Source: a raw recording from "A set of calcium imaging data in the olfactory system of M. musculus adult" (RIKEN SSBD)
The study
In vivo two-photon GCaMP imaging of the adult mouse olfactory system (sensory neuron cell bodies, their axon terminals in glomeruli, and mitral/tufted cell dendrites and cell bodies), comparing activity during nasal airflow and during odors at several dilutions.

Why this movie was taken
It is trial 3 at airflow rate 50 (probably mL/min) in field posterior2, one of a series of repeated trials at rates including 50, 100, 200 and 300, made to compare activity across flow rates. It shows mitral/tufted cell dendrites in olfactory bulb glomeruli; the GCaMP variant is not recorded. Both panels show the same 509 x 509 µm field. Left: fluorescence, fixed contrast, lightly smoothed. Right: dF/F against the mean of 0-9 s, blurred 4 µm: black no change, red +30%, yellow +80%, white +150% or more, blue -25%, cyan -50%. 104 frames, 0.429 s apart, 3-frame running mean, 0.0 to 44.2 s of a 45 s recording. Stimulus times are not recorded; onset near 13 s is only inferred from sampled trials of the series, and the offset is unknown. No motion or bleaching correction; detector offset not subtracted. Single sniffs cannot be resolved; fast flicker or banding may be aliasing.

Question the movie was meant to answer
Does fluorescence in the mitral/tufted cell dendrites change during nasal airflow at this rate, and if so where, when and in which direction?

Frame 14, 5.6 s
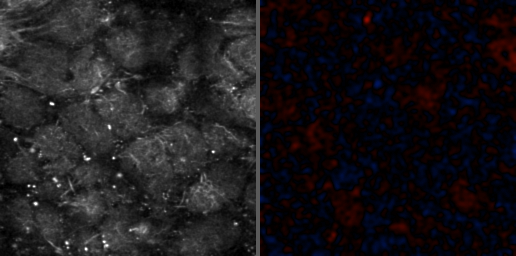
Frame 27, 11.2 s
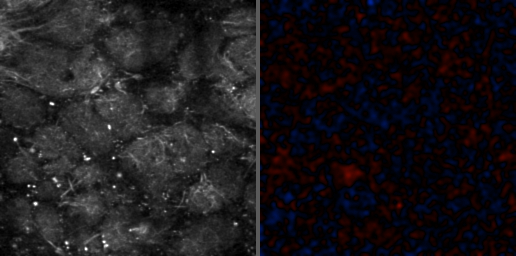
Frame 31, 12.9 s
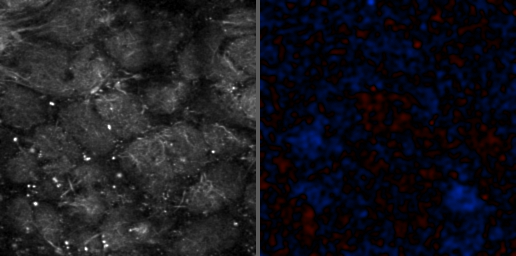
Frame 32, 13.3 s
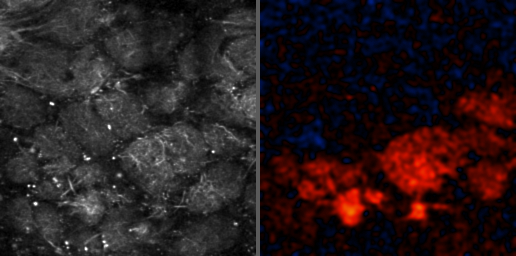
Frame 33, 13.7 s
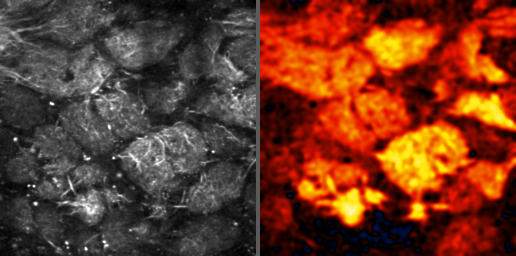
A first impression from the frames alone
Tufts that nearly miss the onset volley seem over-represented among the late responders. Frames: at 13.7-15.9 s these tufts stay dim beside neighbors near the display limit. From 24.5 s the same places rise, and some remain up past 35 s, while the strongest onset tufts (large, ovoid, paired) stay near or below baseline. Inference: onset and offset may be carried by partly complementary receptor channels, or weak onset responders may be held down by inhibition and then released. A possible exception is the late rise next to or overlapping the broad end of the wedge-shaped tuft, which responded strongly at onset.

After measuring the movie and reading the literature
Weakly airflow-driven glomeruli brighten after the airflow ends
In one field of a mouse's olfactory bulb, about half of the spots of nerve-cell dendrites that barely respond when air starts flowing through the nose brighten about ten seconds later, when the air apparently stops, whereas almost none of the strongly responding spots do, and this repeats in all six movies examined.

When air begins to flow through this mouse's nose, most glomerular tufts brighten sharply near 13.5 s. A minority hardly do. The first reader noticed that these near-missing tufts seem over-represented among those that come up later. That is right: in the main movie 10 of 16 weak-onset tufts rise above baseline near 24 s, against 1 of 18 strong ones. In the five other movies the counts are 7-9 of 16-17 against 0-2 of 17-18. The apparent exception beside the wedge is a separate weak-onset tuft.

What could not be tested comes first. No flow trace exists and flow duration was never varied, so 'flow end' is inferred from driven tufts at rate 200 falling as the late tufts rise. No recording of sensory input or inhibition was available. All movies show one field, apparently of one animal.

The pattern is not made by processing. Drift is under half a pixel and both panels agree. The running average smears about a second, not ten. Absolute fluorescence gives the same relation, and it survives removing position, resting brightness or the brightest late tuft. Tiles without outlines agree in every movie. The 24 s step map repeats at r above 0.9, a control step does not.

Several measurements count against a strong reading. Six of 16 weak tufts do not rise. Quiet pre-stimulus windows can yield rank correlations as low as -0.50. The count contrast fails at thresholds of 0.15 and above, and the lower part of the field alone gives p 0.076. It is a tendency, driven partly by modest rises of 0.1-0.2.

The mechanism is open. I first favoured release from suppression, since some tufts dip during flow and then overshoot. A direct test went against it as a general cause: 4 of 13 dipping tufts rise, and 5 of 21 non-dipping ones. Two tufts do behave as if held down by stronger flow, being up at rate 50, nearly flat at 100 and below rest at 200, but that is 2 of 34 with single trials at the higher rates. Separate flow-off input is now the likelier main cause, by elimination rather than by evidence, and a mixture is plausible.

Off responses and rebound are known for odors in juxtaglomerular neurons, and some mitral/tufted cells signal odor decrements. What remains new is the airflow stimulus and the bias of off responses toward weak-onset tufts. The probable source paper could not be read and may show it. Imaging sensory terminals with varied flow duration and gradual flow reduction would decide.

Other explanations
1. Release from flow-driven suppression as the common cause. For: four tufts dip then overshoot; late47 and b110 lower at higher rates. Against: 4/13 dippers vs 5/21 non-dippers rise; r205 dips to -0.23 and barely overshoots. About 20%. Small dips may be hidden by low resting fluorescence.

2. Separate flow-off input: receptors excited as flow ends, or odor or pressure changes at that moment. For: tufts rise without a dip; repeatable map. Against: no direct test. About 45%.

3. Undershoot after strong excitation alone. For: several strong tufts lie 0.03-0.06 below baseline. Against: above-baseline rises in weak tufts. About 5%.

4. Regional grouping (zone, depth, receptor class). For: risers cluster at the lower left and right edges; restricting to y>=130 px weakens it to rho -0.43, p 0.076, 6/12 vs 1/6. Against: relation survives removal of position (-0.44 to -0.48). About 25% as a contributor.

5. Fixed delay from onset. For: late47 and b110 start rising at 17-18 s at rate 50, and duration was never varied. Against: the driven tufts at rate 200 fall at the same time as the late rise. About 15%.

6. Drift, focus, bleaching or display. Against: checks. Under 3%.

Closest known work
Nearest: PMC3578271 (opened): juxtaglomerular neurons with OFF responses that track odor duration, and odor-inhibited neurons with rebound firing in 4 of 7. Same: off and rebound excitation in the glomerular layer. What is left as new: airflow rather than odor, mitral/tufted tufts, and the bias of off responses toward weak-onset tufts.

PMC6397952 (opened): a subset of mitral/tufted cells signals odor concentration increments or decrements. Differs: odor, single units, constant total airflow.

PMC11908152 (opened): excited and suppressed mitral/tufted glomeruli in one field. Differs: odor; no off analysis in the passages read.

PMC8059884 (opened): mitral/tufted suppression nearly always accompanied by reduced glutamate signal, so a dip need not mean lateral inhibition.

PMC13116878 (opened): cites airflow responses in about 50% of glomeruli, varying between glomeruli. No flow-off result in the passages read.

PMC7378796 (opened): sniff-locking of inputs and outputs; no flow-off result in the passages read.

PMC6367436 (opened): strong sparse and weak lateral inhibition; a possible mechanism only.

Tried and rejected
Suppression-release as a general rule: rejected by the dip test (4/13 vs 5/21). Rate-graded hold-down as a general rule: clear in 2 of 34 tufts. 'All weak tufts rise': rejected, 6 of 16 do not in the main movie. Rank correlation alone: demoted because pre-stimulus windows reach -0.50. Plain late>0.1 count: not significant (p 0.13-0.26); it counts decaying onset tails in wedge and c115. Confounds by position, resting brightness, dF/F scaling and late47 alone: do not remove the relation. The 23.6-28 s window at rate 200 gave rho -0.09, because strong tufts were still falling; later windows gave -0.68 and -0.70. Step correlations at rates 100 and 200 are inflated by that fall and not used. Haze could not be subtracted: dark gaps were too variable. Searches ran out before a last query on flow cessation.

